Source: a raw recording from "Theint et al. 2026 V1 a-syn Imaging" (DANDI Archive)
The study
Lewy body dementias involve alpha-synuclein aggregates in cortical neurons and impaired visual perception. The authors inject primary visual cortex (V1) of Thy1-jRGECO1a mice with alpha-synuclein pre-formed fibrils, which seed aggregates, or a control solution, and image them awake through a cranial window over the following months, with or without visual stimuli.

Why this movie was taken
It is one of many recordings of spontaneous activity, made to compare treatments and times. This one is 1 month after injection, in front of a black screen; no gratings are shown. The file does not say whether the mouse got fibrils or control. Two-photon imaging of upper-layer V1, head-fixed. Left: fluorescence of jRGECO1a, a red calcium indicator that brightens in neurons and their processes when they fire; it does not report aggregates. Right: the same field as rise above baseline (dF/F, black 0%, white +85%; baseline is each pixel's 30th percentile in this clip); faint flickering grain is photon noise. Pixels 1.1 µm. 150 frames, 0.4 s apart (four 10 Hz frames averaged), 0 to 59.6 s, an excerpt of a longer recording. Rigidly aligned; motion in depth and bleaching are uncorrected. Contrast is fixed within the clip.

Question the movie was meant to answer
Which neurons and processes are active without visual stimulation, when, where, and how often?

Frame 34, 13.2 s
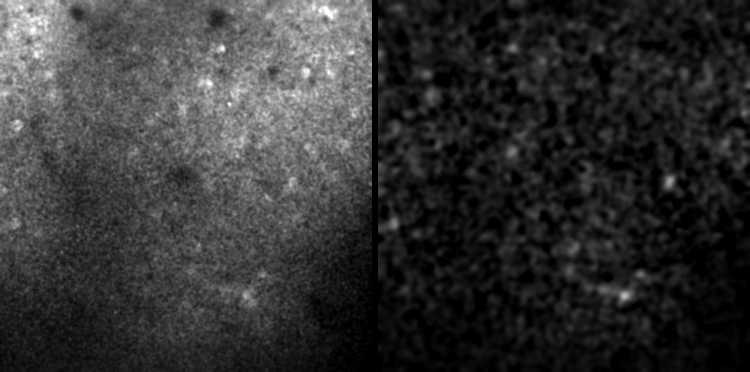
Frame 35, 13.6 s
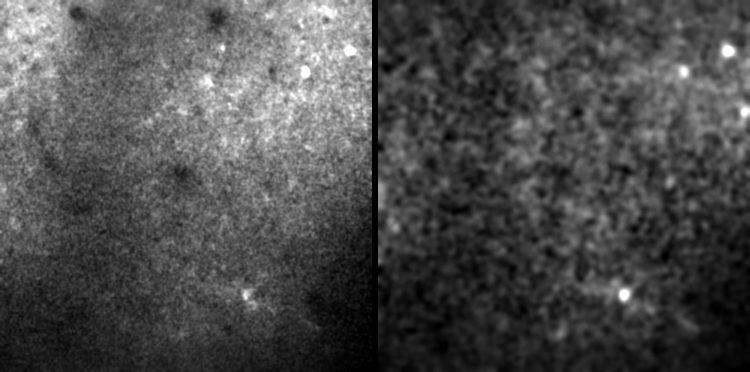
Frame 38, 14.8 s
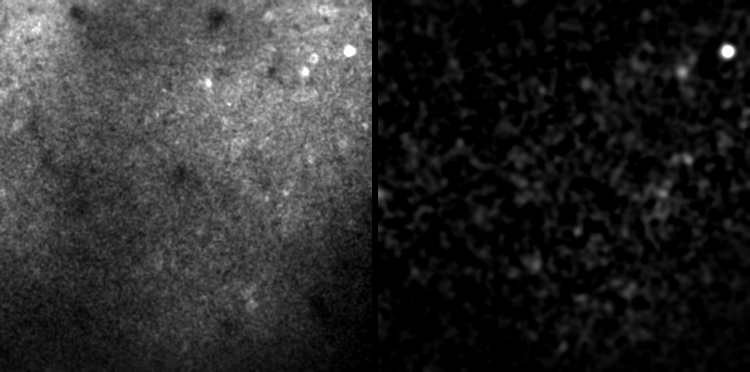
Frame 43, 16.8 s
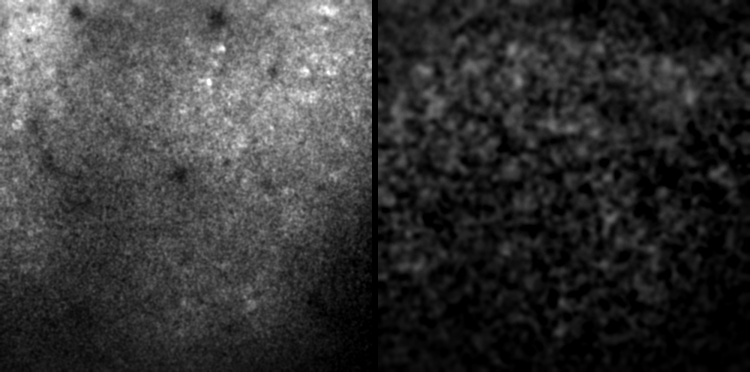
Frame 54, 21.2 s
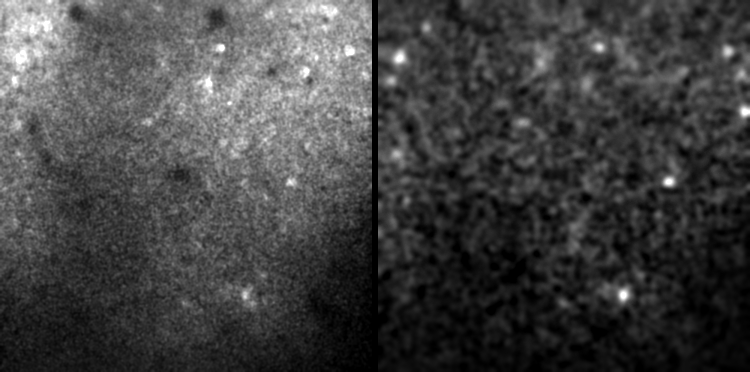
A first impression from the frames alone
The first two co-activations may replay the same firing order, with the same leaders, late member and return. Seen: the lower cell and the mid-right soma rise first (13.2 s; again 20.8 s). The right-edge and upper-right cells then join (13.6 s; 21.2 to 21.6 s). The far upper-right neuron is strongest and lasts longest (14.0 to 14.8 s; 21.6 to 22.0 s). The mid-right soma brightens again about 2 s after the start (15.2 s; 22.4 s). This makes the mid-right soma a possible fifth member, which the summary left out, and adds order to the repeated membership. Inference: a repeated sequence of about 2 s would point to a recurrent pathway through these cells more than to a common arousal pulse, which need not preserve order. Limits: there are only two repeats at 0.4 s sampling, and the mid-right soma also fires at 8.8 and 10.4 s without the ensemble, so chance is not excluded.

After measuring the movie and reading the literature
Same five neurons co-fire twice; order unproven
In one awake mouse facing a black screen, the same five visual cortex neurons brightened together twice within eight seconds, during two brief brightenings of the whole field, but whether they fired in the same order both times could not be established.

Did a few cortical neurons fire as an ordered chain twice, or were they merely recruited together twice? The test that the replay claim needs most, order among the five named cells, came out against it, and the decisive 10 Hz comparison could not be run.

Joint recruitment is real. Five of five cells rose in both of two events, at about 13-15 s and 21-23 s (four of five above the stricter threshold). At the stricter thresholds three or more were active together at no other time in the minute. An unguided search over 156 ROIs ranked these windows the best-matching pair (p 0.003); without the five, the match vanished. Lateral motion was tiny and the ringed neighbour stayed dark after background correction.

Order is mixed. The lower and mid-right cells lead both times. But the far upper-right cell follows them in the first event and starts with them in the second, before the right-edge cell. At most four of ten cell pairs keep a strict onset order; most tie. Timing swaps among the five never reached significance in 12 windows, although the test misses about one planted sequence in five. On the other side, peak times agreed in eight of ten pairs in one background treatment, though not in the other two, and a timing swap over 14 co-active ROIs was below 0.05 in 10 of 12 windows. A differently chosen set and rank tests did not agree. I therefore leave ordered replay possible, at about 15%.

The mid-right return is seen twice, but this cell also fires a doublet at 8.8-10.4 s with the two upper-right cells and without the right-edge cell.

Both events coincide with whole-field rises of about 20%. A smaller rise at 58.8 s leaves all five silent, so the pulse does not recruit them uniformly. A shared input is a reasonable inference; its source is untested, and so is a recurrent pathway. Repeated order alone would not separate them.

Averaging four frames cannot create the shared membership, but it blurs lags below 0.4 s; clipping blurs peaks; the excerpt holds only two events. Later movies of this mouse could be aligned but few cells identified, and no joint event was seen.

The source paper could not be read. Recurring spontaneous ensembles, and sequences within them, are already reported in awake layer 2/3 visual cortex (PMC8376248). What remains is one small instance: ordinary recurrent co-activation, with replay unproven.

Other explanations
(1) Ordered sequence carried by a recurrent pathway (about 15%, raised after the recheck). For: same two leaders, same late-peaking cell, 8 of 10 pairs with the same peak order in one background treatment, and the 14-ROI timing swap p <0.05 in 10 of 12 windows. Against: five-cell swap p 0.10-0.52 in 12 of 12 windows; at most 4 of 10 pairs share strict onset order; far upper-right changes place; peak order fails in the other two background treatments; broad rank tests p 0.18-0.54; N is 2 events. Even real order would not by itself show recurrence, since a travelling or staggered shared input would give it.
(2) Chance coincidence of independent cells (about 5%). For: mid-right and nearer upper-right often fire alone, and five was a post hoc choice. Against: match p 0.003; lower exceeds z 4.5 only in the two events.
(3) Depth motion, brightness or processing artefact (about 5%). For: about 20% field brightening, depth motion uncorrected. Against: discrete somata rise after local ring correction while the ringed neighbour stays near 0, and lateral registration is unchanged.
(4) Fibril-related hypersynchrony: untestable, treatment not given (remaining 5% covers this and other causes).

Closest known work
Nearest opened: PMC8376248 (keyword passages), Long-term stability of cortical ensembles. Same: awake mouse layer 2/3 visual cortex, two-photon, spontaneous ensembles with recurring members, temporal sequences found with seqNMF in ~1 s windows, locomotion-correlated cells. Differs: about 12 Hz, 5 min sessions, GCaMP6, static blue screen, many cells. Left as new here: only this one instance in a jRGECO1a mouse, of unknown treatment.
PMC8643497 (passages): fibril-seeded mice, awake layer 2/3 S1, pairwise correlation raised during whisking, not at rest; other area, nine months, no order analysis in the passages read.
PMC5030095 (passages): in darkness most V1 excitatory cells do not respond to locomotion; partly against a simple locomotion account.
Not opened, abstracts only: PMC3689151 (repeated sequences in CA3 ex vivo); PMC12160389 (stereotyped dynamics in developing ferret visual cortex); PMC5519560 (coherent neuropil fluctuations in mouse V1).

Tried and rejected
Motion, repeated frames and clipping as sole causes. First-threshold rank correlation rho 0.60, p 0.013, n 16: not kept, because onset, half-rise, peak and centre-of-mass ranks in wider windows gave p 0.18-0.54. My first draft said the wider timing-swap result failed on a modest change of window; 12 windows show it mostly holds, so that statement is withdrawn. It is still not accepted as a replay, since it fails for the five named cells. A template search for a third occurrence found none (best elsewhere 3.9, null 95% 4.6, p 0.17). Low swap p in some other movies was not counted, as those pairs were selected for matching timing. A planted five-cell sequence was detected in 80% of simulations, so the five-cell test can miss one in five.
PROCESSING: four-frame averaging cannot create shared membership, but it hides lags under 0.4 s and can turn small timing differences into ties or apparent one-frame lags. Single-plane imaging leaves depth motion possible. The 60 s excerpt limits N to 2 and favours a striking pair. Display clipping can move apparent peaks.

